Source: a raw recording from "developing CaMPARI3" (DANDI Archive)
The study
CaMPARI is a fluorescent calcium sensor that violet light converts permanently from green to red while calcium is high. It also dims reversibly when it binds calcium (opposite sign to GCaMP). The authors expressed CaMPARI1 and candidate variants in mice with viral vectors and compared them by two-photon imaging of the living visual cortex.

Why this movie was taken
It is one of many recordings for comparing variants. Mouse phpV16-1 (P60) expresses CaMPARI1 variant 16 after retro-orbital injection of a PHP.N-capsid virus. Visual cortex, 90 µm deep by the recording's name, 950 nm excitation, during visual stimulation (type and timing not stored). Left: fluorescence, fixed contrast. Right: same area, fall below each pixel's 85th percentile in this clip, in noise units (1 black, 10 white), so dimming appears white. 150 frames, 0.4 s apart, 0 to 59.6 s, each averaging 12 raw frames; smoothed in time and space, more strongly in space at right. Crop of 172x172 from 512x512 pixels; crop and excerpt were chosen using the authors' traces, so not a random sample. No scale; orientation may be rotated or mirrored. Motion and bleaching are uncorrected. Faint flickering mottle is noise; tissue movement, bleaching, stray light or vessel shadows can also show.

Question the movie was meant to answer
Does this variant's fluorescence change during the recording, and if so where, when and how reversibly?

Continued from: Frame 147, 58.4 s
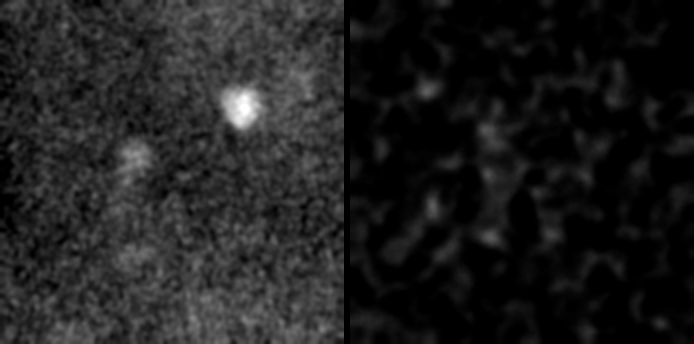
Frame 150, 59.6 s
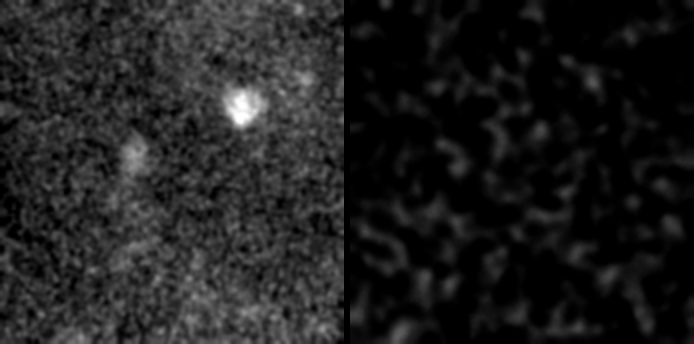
The recording ends without a convincing calcium response in either main soma. Dimming overlaps the dimmer cell's upper flank at 58.8 to 59.2 s, then shrinks to a thin arc along that flank by 59.6 s as the soma narrows. Calcium-bound CaMPARI should dim the cytoplasm more broadly, so a small shift or focus change fits better. The faint line toward the hazy profile breaks up by 58.8 s, weakening the case for calcium in a dendrite, while the haze itself loses its compact form. The brighter soma stays bright, with weak dimming only just beyond its upper edge, where small shifts probably acted before.

Over the minute, the dimmer cell lost about 15% of its fluorescence above the surrounding tissue, mostly after 36 s, and its spell from 36.4 to 44.4 s and its brief candidate near 53 s remain unproven. The profile at the lower edge also faded, and the dimming map is now broadly higher than at mid-clip, although the field has lost only about 1%. The brighter soma ends no fainter than it began, so bleaching alone does not explain the dimmer cell's loss; slow focus drift may, and higher calcium in that cell cannot be excluded. Without stimulus timing or an independent activity measure, the clip cannot separate these.

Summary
CaMPARI1 variant 16 should dim when a neuron fires: calcium enters, calcium-loaded calmodulin binds its partner peptide, and the chromophore darkens until calcium is cleared. Few cells are labelled here: one bright soma, one dimmer soma, a hazy profile that is probably a deeper cell or process, and a partial profile at the lower edge.

The bright soma varied without a net loss. Relative to nearby tissue it was about 7% brighter at 22–34 s than in the first 16 s, dipped by about 9% near 39 s and recovered by 42 s. Other patches, as at 43.2–43.6 and 49.2–49.6 s, stayed at its upper edge while the cell sat slightly lower, so small tissue shifts probably acted. The dimmer soma lost about 15% over the minute, mostly after 36 s. It ran about 14% low at 36.4–44.4 s, returned at 45.2–45.6 s, and dimmed again across its body at 52.8–53.6 s. The lower-edge profile also faded and the dimming map rose broadly late in the clip, although the field lost only about 1%. With the bright soma ending no fainter than it began, slow focus drift explains this better than bleaching.

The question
The movie answers only partly. Fluorescence does change, by about 10–20% in the somata and partly reversibly, but no change can be assigned to calcium. The best candidates are the dimmer soma's low spell (36.4–44.4 s), the bright soma's dip (38.8–41.2 s) and the dimmer soma's brief dimming (52.8–54.4 s). Their size suits the sensor: CaMPARI1 neurons in mouse visual cortex fall by a median of about 10% at peak (PMC9871923). However, the first two overlap with each other and with dimming of the tissue between the cells, and the dimmer soma regains its signal as its process sharpens. The third recovers faster than purified CaMPARI1 releases calcium (about 0.29 per second, PMC6202339), and its strength was matched where no cell is visible. In another recording from this mouse, 110 µm deep, one soma stayed about 17% dimmer for 14 s and filled clearly in the dimming map. Changes of this size in a bright cell are therefore visible with this variant, although that cause is unproven too. Without stimulus timing or an independent activity measure, small calcium responses here cannot be separated from movement.

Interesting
1. The bright soma looks filled, whereas the dimmer one sometimes has a darker centre (37.6 s). The dimmer cell may exclude sensor from its nucleus while the bright one does not; with GCaMP, nuclear filling often accompanies weaker responses (PMC9699699). Low confidence, since the bright soma's core is clipped by the display and focus could also do this. Test: z-stacks with a nuclear stain.

2. A tapered extension repeatedly leaves the dimmer soma, often toward the haze (35.2 s) but once slanting away from it (45.2–46 s). It may be one or more proximal dendrites, with the haze a continuation or another cell. Moderate confidence in a process, low in a connection. Test: z-stack tracing, then interneuron and astrocyte markers, since identity is unknown at this depth.

3. Around 38.8–41.2 s both somata and the tissue between them dim together. A shared visual drive reaching cells and neuropil could do this, but so could a tissue shift or a vessel shadow. Low confidence in calcium. Test: motion correction, stimulus timing, and a calcium-insensitive red marker imaged alongside.

